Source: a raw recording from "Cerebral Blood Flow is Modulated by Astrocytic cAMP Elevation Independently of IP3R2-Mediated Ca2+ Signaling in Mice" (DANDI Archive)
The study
The authors ask whether raising cAMP in mouse cortical astrocytes changes blood vessel diameter, and whether this needs calcium release through the IP3 receptor type 2. bPAC, a bacterial enzyme that makes cAMP under blue light, is expressed in astrocytes by AAV. Control mice, receptor knockouts, startle and whisker stimulation serve as comparisons.

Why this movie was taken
It is one of many recordings, not chosen for what it shows, and may be uneventful. It is from a bPAC mouse (C57BL/6J male, about 10 weeks, ketamine-xylazine anaesthesia). Somatosensory cortex is viewed from above with a one-photon macroscope. Left: fluorescence of a red astrocyte calcium indicator, brighter when calcium rises; vessels are dark and single cells are not resolved. Right: smoothed brightness change from the first 14 s (mid-grey none, white +20%, black -20%). Blood volume, movement and bleaching also alter brightness; neither motion nor bleaching is corrected. A 25 ms blue-light pulse is expected at about 14 s, but its time is not stored and the flash is not clearly visible. The excerpt runs 0 to 89.4 s in 150 frames, each averaging 3 raw frames taken at 5 Hz (0.6 s per frame). Scale not recorded.

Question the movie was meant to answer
Does the astrocyte calcium signal change after the blue-light pulse in a bPAC mouse, and if so in which direction, when and where?

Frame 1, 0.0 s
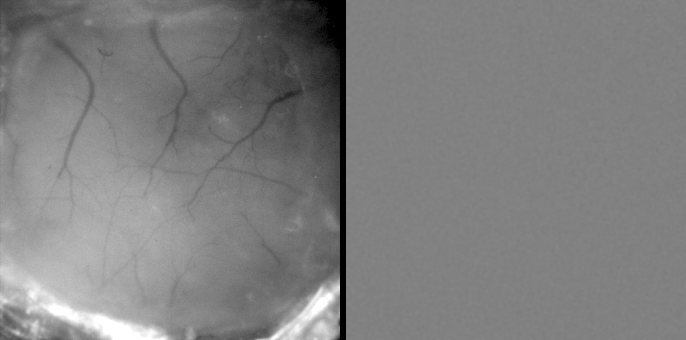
Cortical astrocytes tile the somatosensory cortex and wrap its vessels with endfeet, so they sit between neurons and blood flow. Here they carry a calcium indicator, whose light is pooled from thousands of unresolved cells and their fine processes, mostly in the upper cortex. The branching pial vessels look dark because haemoglobin absorbs light and the vessels hold no indicator. In astrocytes generally, Gq-coupled receptors, driven for example by noradrenaline, make IP3, which opens type 2 IP3 receptors on the endoplasmic reticulum and releases calcium. cAMP is a separate messenger that acts through PKA and Epac; whether it feeds into calcium release is what this experiment probes. A brief blue pulse should switch on bPAC, and because cAMP then has to build up and act on its targets, any calcium response would probably take seconds and outlast the flash.

For now the astrocyte population is at rest. The change map is uniformly mid-grey, in the close-up too, so no patch of cortex departs from its baseline calcium, as expected before stimulation and under ketamine-xylazine, which is known to suppress spontaneous astrocyte calcium activity. The uneven raw brightness probably reflects indicator expression, illumination and overlying tissue, and cannot be read as regional calcium differences.

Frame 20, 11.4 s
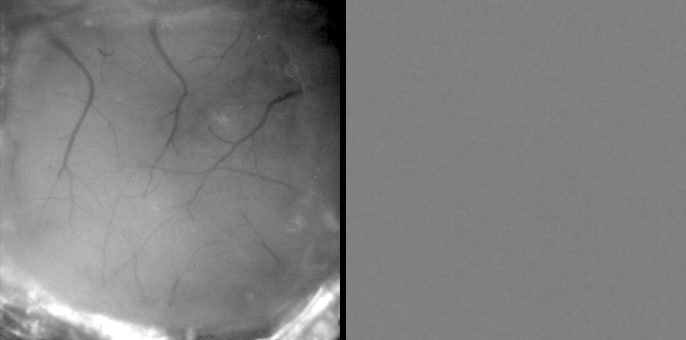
The astrocyte population stays at its resting calcium level through these 11 s, with no wave, local burst or network-wide rise. The change map remains an even mid-grey, and its slight shifts in shade are no larger than the frame-to-frame flicker. Because the baseline is averaged over this same period, a steady calcium level would look grey whatever its value, but a sizeable population-wide transient would still stand out. Small, unsynchronised events in single cells or fine processes could be going on and cancel out in the pooled light.

The pial vessels also keep their course and visible width, so no large change in vessel diameter or blood volume is disturbing the signal. This quiet stretch suggests that the imaging light alone is not driving an obvious calcium response through bPAC. It also gives a stable reference, so a clear departure after the expected pulse at about 14 s would be hard to put down to ongoing spontaneous activity.

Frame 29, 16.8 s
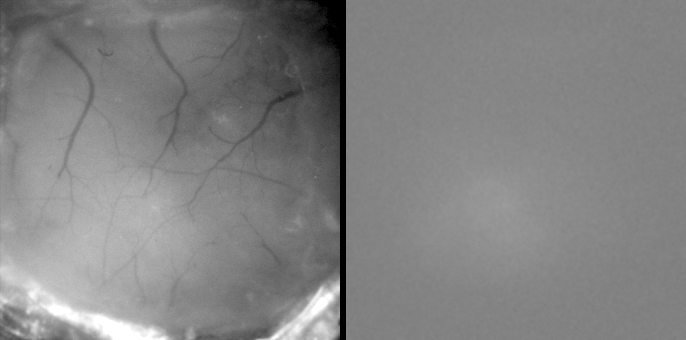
The astrocytes in one broad patch of cortex are starting to raise their calcium. Their pooled signal stays flat through 15.6 s, is about 1.4% up at 16.2 s and about 3.5% up at 16.8 s around the fine distal branches of the pial vessels, fading smoothly outwards. If the pulse came near 14 s, a lag of about 2 s would suit cAMP building up through bPAC and then acting on calcium release, directly or through released transmitters. The centred patch could mark where blue light or bPAC expression is strongest, though scattering also blurs its edges.

Two growing frames make this more than flicker, but they do not settle the cause. With the pulse time unstored, the patch could be leaked flash light, or blue-light photoswitching, which some red indicators show. Either should fade rather than build: in R-GECO1 the photoactivated state decays with a half-life of about 0.6-0.9 s (PMC3586699), whereas a calcium response should keep growing for seconds. The pial vessels do not visibly change width and leave no imprint on the change map, so a blood-volume change is a less likely cause.

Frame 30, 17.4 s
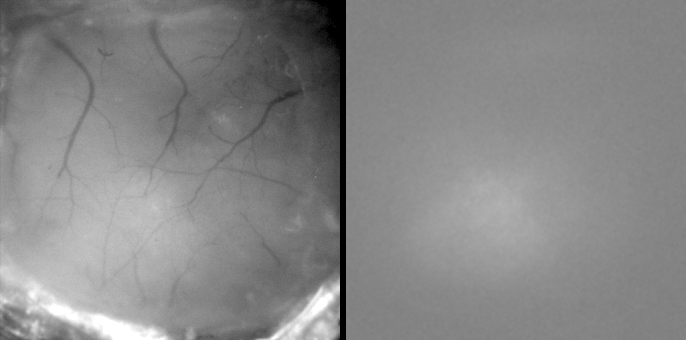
The astrocytes in this patch are now clearly raising their calcium together. Within 0.6 s their pooled signal roughly doubles, to about 7% above baseline at the centre, and the surrounding cortex rises more weakly. Each step since 15.6 s has been larger than the last, roughly 1.3, 2 and 3%. This growth weakens the leaked-flash and photoswitching explanations, since either should have faded after a brief pulse.

The patch brightens in place, with no front moving outward. Many astrocytes are therefore probably responding in parallel to a shared drive, rather than passing a calcium wave from cell to cell, which in cultured astrocytes travels at only about 10-20 micrometres per second (PMC5640625). An accelerating rise would suit store release, in which calcium sensitises IP3 receptors to open further, but these frames cannot identify the source. Nor can they separate cAMP acting inside each astrocyte from a transmitter or metabolite released in response to it. In cultured astrocytes a light-driven Gs-coupled receptor raised calcium through adenylyl cyclase and phospholipase C, mostly by way of released ATP (PMC4169180), so both routes are plausible.

The pial vessels keep their visible width, so any dilation or constriction is too small to see or has yet to develop.

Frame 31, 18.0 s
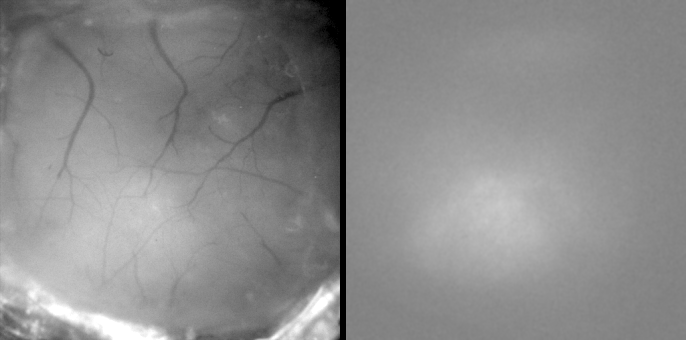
The astrocytes keep raising their calcium, and the pooled signal at the centre of the patch now reaches about 10% above baseline. The gain over these 0.6 s, about 3.3%, equals the one before, so calcium is still entering the cytosol faster than pumps clear it, but the early acceleration has given way to a steady climb. A short self-amplifying start, as in store release, would fit this, and so would a drive that builds up and levels off.

The peak stays in place while the flanks brighten with it, so astrocytes across the patch still seem to share a drive. The surrounding cortex also rises, and a faint separate band appears near the far window edge, between the trunks of the pial vessels. Because cortex between them responds slightly less, local differences in bPAC expression, indicator expression or light dose probably shape the response.

Continued growth over more than a second rules out a leaked 25 ms flash. The vessels show no visible width change, so reduced blood absorption is unlikely to explain most of this rise.

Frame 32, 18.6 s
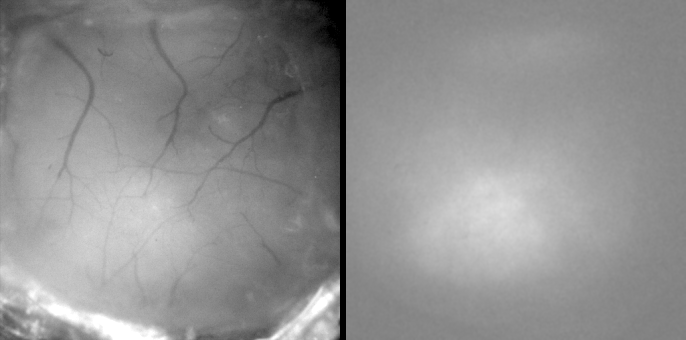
The astrocytes are still climbing towards their calcium peak: the pooled signal at the patch centre is now about 13% above baseline. The latest gain of roughly 3-4% resembles the previous step, so net calcium entry into the cytosol continues without obvious slowing, although indicator kinetics may smooth the true time course.

Cortex outside the patch and the separate band near the far window edge also brighten, while the strongest response stays in place. Astrocytes over much of the window therefore seem to respond, to different degrees. Widespread cAMP production could explain this, but so could a brain-wide noradrenaline release, and scattered light from the patch adds to its surroundings.

The patch overlaps the brightest raw fluorescence. Its larger percentage change may thus partly reflect more indicator relative to background fluorescence, rather than a larger calcium rise per cell. The pial vessels still show no visible width change.

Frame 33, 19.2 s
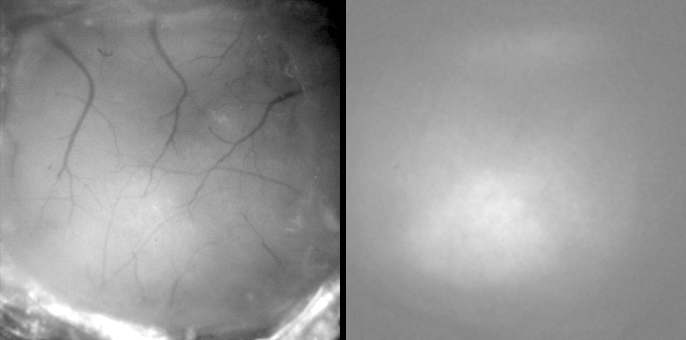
Calcium is still rising across the astrocyte population, with the pooled signal at the patch centre now about 16% above baseline. The latest step, roughly 2-3%, is no larger than the previous ones and perhaps slightly smaller. Clearance by SERCA and plasma-membrane pumps may be starting to catch up with calcium entry or release, but one step cannot show this, and the indicator becoming less responsive at high calcium would look similar.

The flanks gain almost as much as the centre, so the bright region looks wider although its peak has not moved. This fits astrocytes with weaker or later responses rising in place; a slow spread of a released messenger is possible, but no travelling front is visible. The band near the far window edge also strengthens while the cortex between stays dimmer, so the response is still regionally uneven. The pial vessels keep their visible width, so any vascular effect of this calcium rise has yet to show at this resolution.

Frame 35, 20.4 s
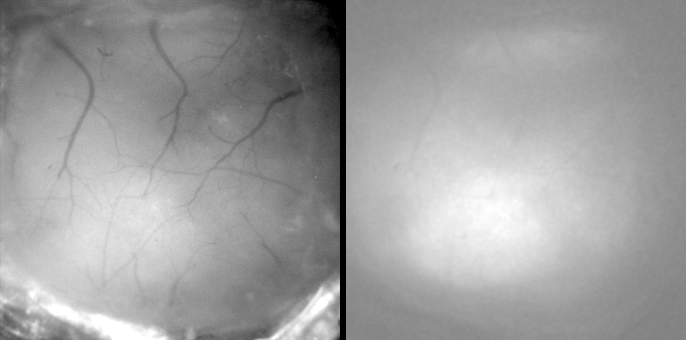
The astrocytes are still raising their calcium, but growth at the patch centre is slowing while cells around it catch up. The centre reaches about 19% above baseline, gaining roughly 3% in 1.2 s, about half the earlier rate. Pumps may now nearly balance release or entry, although indicator saturation could look the same and the change map is close to its 20% ceiling. The flanks gain as much or more, especially toward the pial trunks, so weaker or later-responding astrocytes probably account for the widening; a diffusing messenger remains possible, but no sharp front appears.

A faint dark line now follows one pial trunk on the change map, with weaker traces along other vessels. Slight dilation, with more blood absorbing light, could cause this, but so could a small tissue shift or simply a weaker signal rise over the indicator-free vessel. The trunks show no clear width change in the raw view, so a vascular response is not established.

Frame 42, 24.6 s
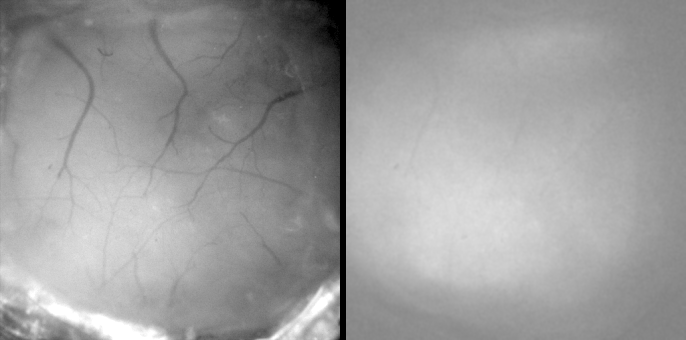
The astrocytes pass their calcium peak and begin to recover. The pooled signal at the patch centre holds near 19% above baseline until about 21.6 s, close to the map's ceiling, then falls to roughly 13-14% by 24.6 s. Clearance by SERCA and plasma-membrane pumps now probably outpaces release or entry. In neurons a 50 ms flash on bPAC gave cAMP-gated currents that took about 10 s to fall by half (PMC8522238), so cAMP may still be high here; if so, store depletion or IP3-receptor inactivation could be ending the rise, though neither is visible.

The surrounding astrocytes run later. Near flanks peak at about 21.6 s and more distant cortex at about 22.8 s, and cortex well outside the patch had reached half its peak about 1 s after the patch centre. The far flank then declines only slightly, so the response flattens into a broad, shallow elevation. Cells that responded first and most strongly thus recover first. A graded delay with distance could come from a weaker light dose or lower bPAC level slowing the response, or from a released messenger spreading; the map cannot separate them.

Increased blood absorption could add to the fall, but the pial trunks show no clear widening and their faint traces on the map barely strengthen.

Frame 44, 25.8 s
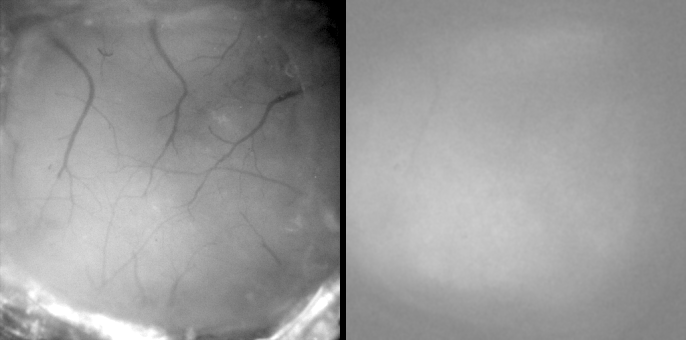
The astrocytes are now recovering together: calcium falls in the patch that responded first, in the flanks that had held up, and in the separate band near the far window edge. The pooled signal at the patch centre drops from about 13-14% to roughly 11% above baseline in 1.2 s, a pace similar to the earlier decline. The flanks lose about 2%, so the late-responding cells have also passed their peak, and clearance now exceeds release or entry across most of the window. No receding front appears, which suits each cell pumping calcium back locally. Because the original centre started down first, the patch is now nearly level, and its flank is as high as the centre.

The faint traces over the pial trunks weaken along with the calcium signal. Growing dilation should have strengthened them, so they more likely reflected a smaller signal rise over indicator-free vessels, or a slight tissue shift. Trunk width does not visibly change, but increased blood in unresolved capillaries could still contribute to the dimming.

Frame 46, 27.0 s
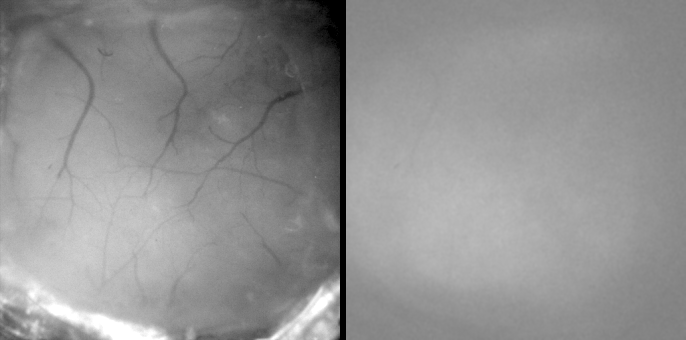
The astrocytes are still clearing calcium, and the response is flattening towards baseline across the window. The pooled signal at the patch centre falls steadily from about 11% to roughly 8% above baseline, while the flanks lose about 2% and the band near the far window edge about 1%. Since 24.6 s, each 1.2 s has removed a broadly similar fraction of what was left, about a fifth to a quarter, as expected if pumping slows when less calcium remains in the cytosol. A fading drive for calcium release or entry could give the same curve, and mixed early and late cells blur it.

The highest remaining signal has drifted from the original centre to the flank that peaked later. This follows from earlier cells recovering earlier and needs no moving wave. No second rise appears. Any cAMP still present is therefore not holding calcium at its peak. The pial trunks show no clear width change and their map traces stay faint, so the frames offer no sign of large-vessel dilation, although capillary blood could still contribute to the dimming.

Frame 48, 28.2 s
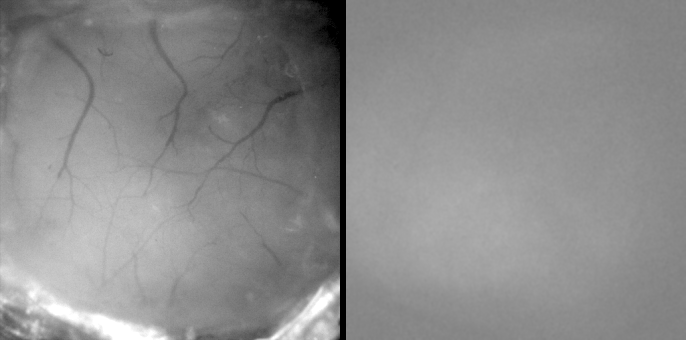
The astrocytes keep lowering their calcium, and the response is now modest everywhere. The pooled signal at the patch centre falls from about 8% to roughly 6% above baseline. The flanks around the pial trunks lose about 2%, and the separate band near the far window edge has almost merged into its surroundings. What remains is highest over the original patch and its late-peaking flank, so cells that rose most, though among the first to start falling, still hold the largest residual. The patch took about 5 s to lose the first half of its peak and then about 3 s per further halving, a pace that probably reflects fading release or entry combined with pumping, not pump speed alone.

Strongly and weakly responding cortex lose a similar fraction, about a quarter to a third in 1.2 s, rather than a similar amount. Local calcium clearance scales in this way, whereas a uniform rise in blood absorption would not, though a small vascular share cannot be excluded. The traces over the pial trunks have faded with the calcium signal and trunk width looks unchanged, so the frames give no support for sustained large-vessel dilation.

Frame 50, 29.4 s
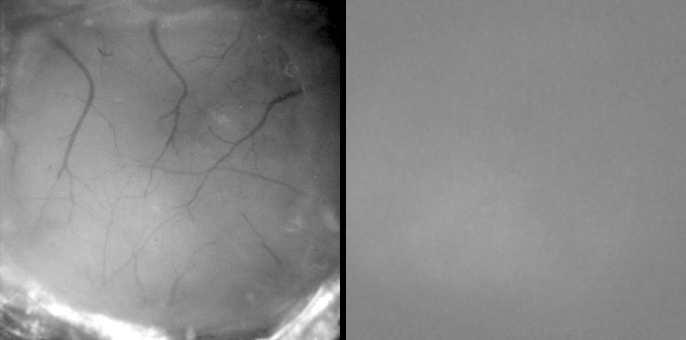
The astrocytes have nearly finished this calcium transient, and recovery is slowing in absolute terms. The pooled signal at the patch centre slips from about 6% to roughly 4% above baseline, while the surrounding cortex loses about 1-1.5% and now sits about 1.5-3.5% up. The original patch and its late-peaking flank are still faintly the highest, and no region has visibly fallen below its resting level.

Taken with the earlier frames, the patch spent about 8.5 s above half its peak, from 17.9 to 26.3 s. The weaker surrounding cortex spent nearly the same time above half of its own peak, only about 1 s later. The response thus kept one time course over the window at different strengths, which suits a slow, tissue-wide astrocyte response, although indicator kinetics stretch it. If cAMP remains raised, as known bPAC kinetics would allow, the cells seem to turn it into a transient rather than a sustained calcium rise; cAMP itself is not measured here.

The pial trunks keep their visible width and barely mark the change map. With only a few percent left, bleaching or capillary blood volume could now shift the apparent baseline as much as calcium does.

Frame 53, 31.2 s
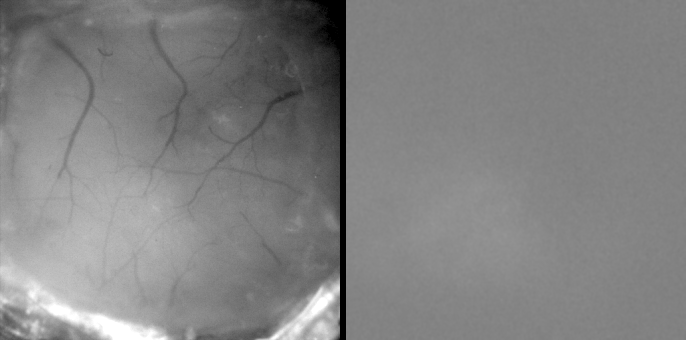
The astrocytes are settling close to resting calcium, about 15 s after the rise began. The pooled signal over the original patch slips gradually from about 4% to roughly 2-3% above baseline, and the surrounding cortex from about 1.5-3.5% to about 1.5% or less, with the band near the far window edge already back at baseline. Clearance has probably removed most of the extra calcium, and any remaining drive for release or entry must be weak or offset by pumping.

The residual still sits over the fine distal pial branches, where the response began, so the cells most strongly engaged appear to finish last. A larger starting rise decaying at a similar rate would suffice to explain this, without slower pumps there.

The cortex loses signal by similar small amounts over much of the window, so bleaching or blood volume could contribute to these last steps. No region clearly drops below baseline, no second calcium rise appears, and the pial trunks keep their visible width.

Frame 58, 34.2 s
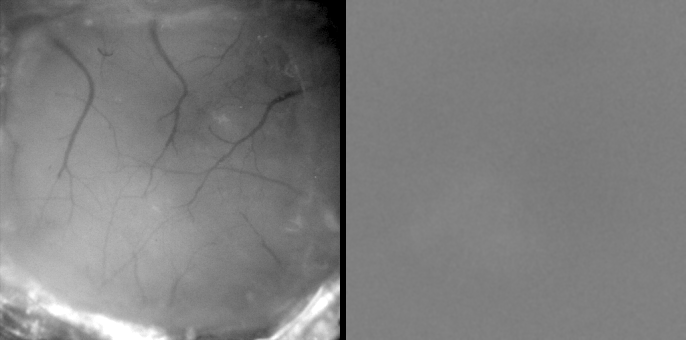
The astrocytes have brought their pooled calcium signal back to rest. Over these 3 s the original patch drifts down from about 2-3% to roughly 0.3-0.5% above baseline, while the surrounding cortex passes through its starting level. The decline is slow and in place, as expected when pumps remove the last of the extra calcium and little new release or entry opposes them. The faint remainder still lies over the fine distal pial branches, supporting the view that the most strongly responding astrocytes finish last.

Cortex on the pial-trunk side of the patch and the band near the far window edge now sit about 0.5-0.7% below baseline. That could be the start of a calcium undershoot, but uncorrected bleaching or slightly more capillary blood would look the same, and the dip is only a little larger than the flicker. The pial trunks show no clear width change and leave no distinct trace on the map. If cAMP is still raised, it is not producing a second visible calcium rise.

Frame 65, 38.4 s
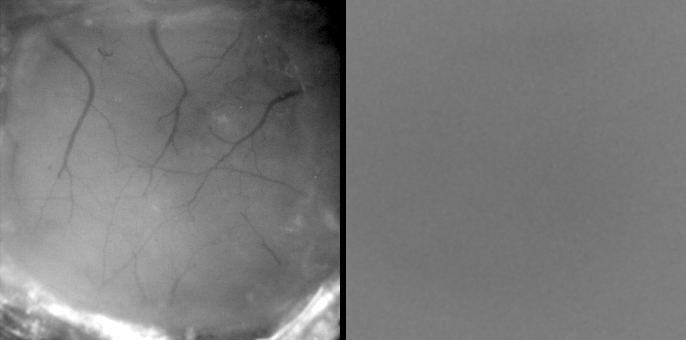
The astrocytes have ended their visible calcium transient, and the pooled signal now slips below its starting level. The original patch crosses baseline at about 34.5 s, stops standing out from its neighbours by about 37 s, and ends roughly 2% below baseline within a broad, shallow dip. The dip includes the middle of the window and cortex toward the far pial trunk, while some marginal cortex stays within about 1% of baseline.

Calcium could be undershooting rest if pumps still outpace reduced release or entry, and partly emptied stores would favour that. Bleaching would also lower the signal steadily, although the flat start argues against a fast rate, and the drop over these 4 s is much faster than any earlier drift. More capillary blood would absorb extra light over a similarly broad area. The pial trunks show no clear widening and leave no distinct dark trace on the map, which argues against obvious large-vessel dilation but leaves capillaries open.

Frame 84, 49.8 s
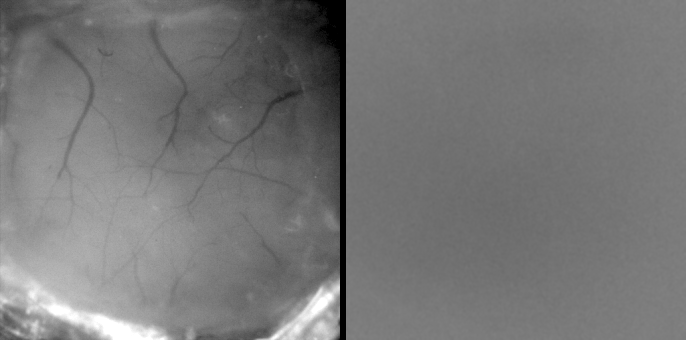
The astrocyte population stays out of its calcium transient, and the pooled signal settles into a shallow dip rather than returning to its starting level. Over 11 s the original patch sinks by only about another 1%, to nearly 3% below baseline, with little further change after about 46 s.

The deepest part of the dip has shifted from the middle and far side of the window to the fine distal pial branches, where calcium rose most. Astrocytes that responded most strongly may now be resting lower, perhaps because their stores are partly depleted or cAMP is restraining release; both are guesses. The overlap is not decisive, since bleaching or a calcium fall would show most where indicator makes up more of the light, and extra capillary blood could also dim this patch.

The fall has levelled off, which steady bleaching alone would not do, although a slow recovery could be masking it. The pial trunks show no clear width change, and no second calcium rise appears.

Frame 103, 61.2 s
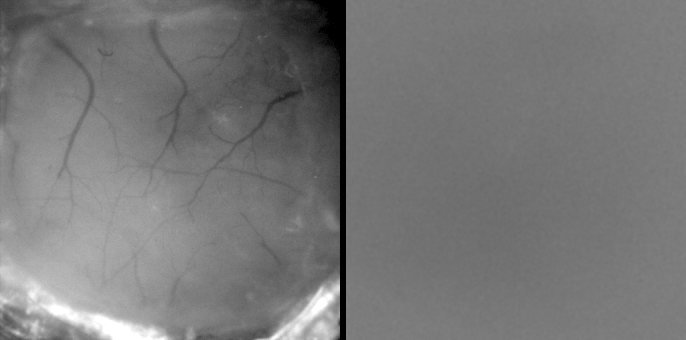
The astrocyte population stays at its new, slightly lower signal level, with no second calcium rise, wave or local burst in these 11 s. The dip over the fine distal pial branches holds at roughly 2.5-3% below baseline. It may be 0.2% shallower, but that is no larger than the flicker. Steady bleaching should have deepened it, so bleaching alone now explains the dip less well, unless a slow calcium recovery is offsetting it. Lower resting calcium, or slightly more capillary blood, remains possible.

A very faint light trace now follows the pial trunks on the change map, clearest along the lower part of the middle one. It is roughly the reverse of the dark traces seen at the calcium peak, as expected when the tissue around indicator-free vessels dims more than the vessels do. Slight narrowing or a tiny tissue shift could add to it on the middle trunk, but no trunk clearly changes width in the raw view, so constriction is not established. If cAMP is still raised, it is not re-triggering a visible calcium response.

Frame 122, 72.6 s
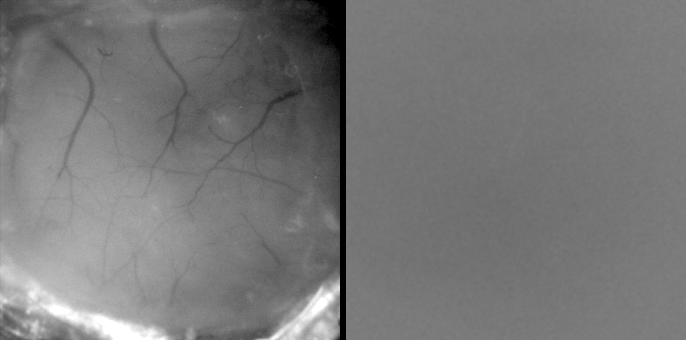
The astrocyte population stays in the same quiet state, with no second calcium rise, wave or local burst over these 11 s. The shallow dip over the fine distal pial branches still sits at roughly 2.5% below baseline, with changes no larger than the flicker, and the window margins remain nearer baseline.

The dip has now lasted over 30 s, longer than the calcium transient itself. A brief overshoot of the pumps would probably have corrected by now. A lasting shift in resting calcium, slow store refilling or slightly more capillary blood fits better, but the pooled light cannot separate them. The plateau again argues against steady bleaching as the only cause, unless a slow recovery is masking it.

The faint light trace along the pial trunks persists and is still strongest at the lower middle trunk. Trunk width does not clearly change, so tissue dimming around the vessels explains most of it, and a tiny shift remains as plausible as constriction for the excess.

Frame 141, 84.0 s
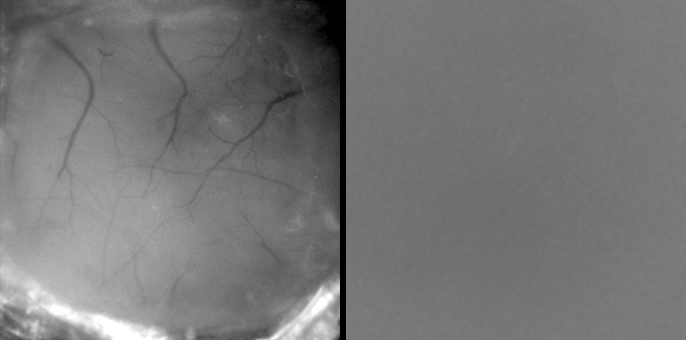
The astrocyte population stays quiet, with no second calcium rise, wave or local burst through 84 s, about 70 s after the expected pulse. The dip over the fine distal pial branches remains between 2.5 and 3% below baseline. From about 80 s the whole view, including the bone at the window's edge, dims by about 0.3-0.4% together, which points to illumination or another global effect rather than to astrocytes. The cells thus gave one calcium transient and have not repeated it. Any cAMP made by bPAC may by now have been largely broken down by phosphodiesterases, but cAMP is not measured here. Partly depleted stores could also keep astrocytes quiet, as could the anaesthesia, since they were equally silent before the rise.

The faint light trace along the lower middle pial trunk waxes near 78 s and weakens again within seconds. That suits small tissue movements, or possibly slight spontaneous changes in vessel calibre, better than a sustained constriction, and the trunk shows no clear width change. The lasting dip still cannot be assigned to lower resting calcium, capillary blood or some bleaching.

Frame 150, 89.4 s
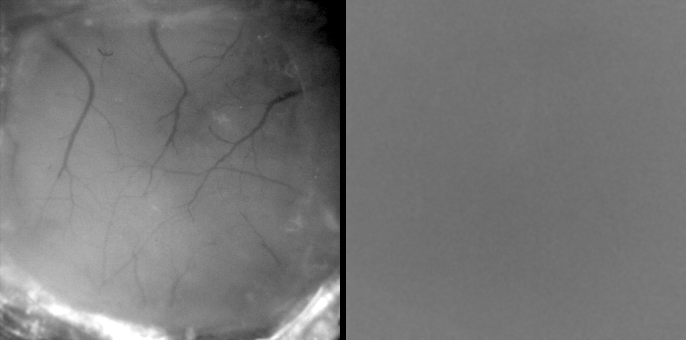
The astrocyte population ends the recording quiet, with no second calcium rise, wave or local burst. The dip over the fine distal pial branches ends near 3% below baseline, slightly lower only because the whole view has dimmed, so its cause, whether lower resting calcium, capillary blood or some bleaching, remains open.

The faint light trace along the pial trunks is still present, as expected when the tissue around indicator-free vessels has dimmed more than the vessels, and trunk width looks unchanged.

Over the whole movie, the astrocytes raised calcium once, from about 2 s after the expected pulse. The rise was strongest over the distal branches, peaked near 19% at 20-22 s, reached surrounding cortex about 1 s later and more weakly, and was back at its starting level by about 34-35 s. That timing fits bPAC-made cAMP driving calcium release, with or without a released transmitter. One recording alone cannot exclude arousal-linked noradrenaline or a direct light effect. Two control recordings from the same study show no such rise, which makes an effect of the light on indicator or tissue alone unlikely. Whether type 2 IP3 receptors are needed is left to the knockout mice.

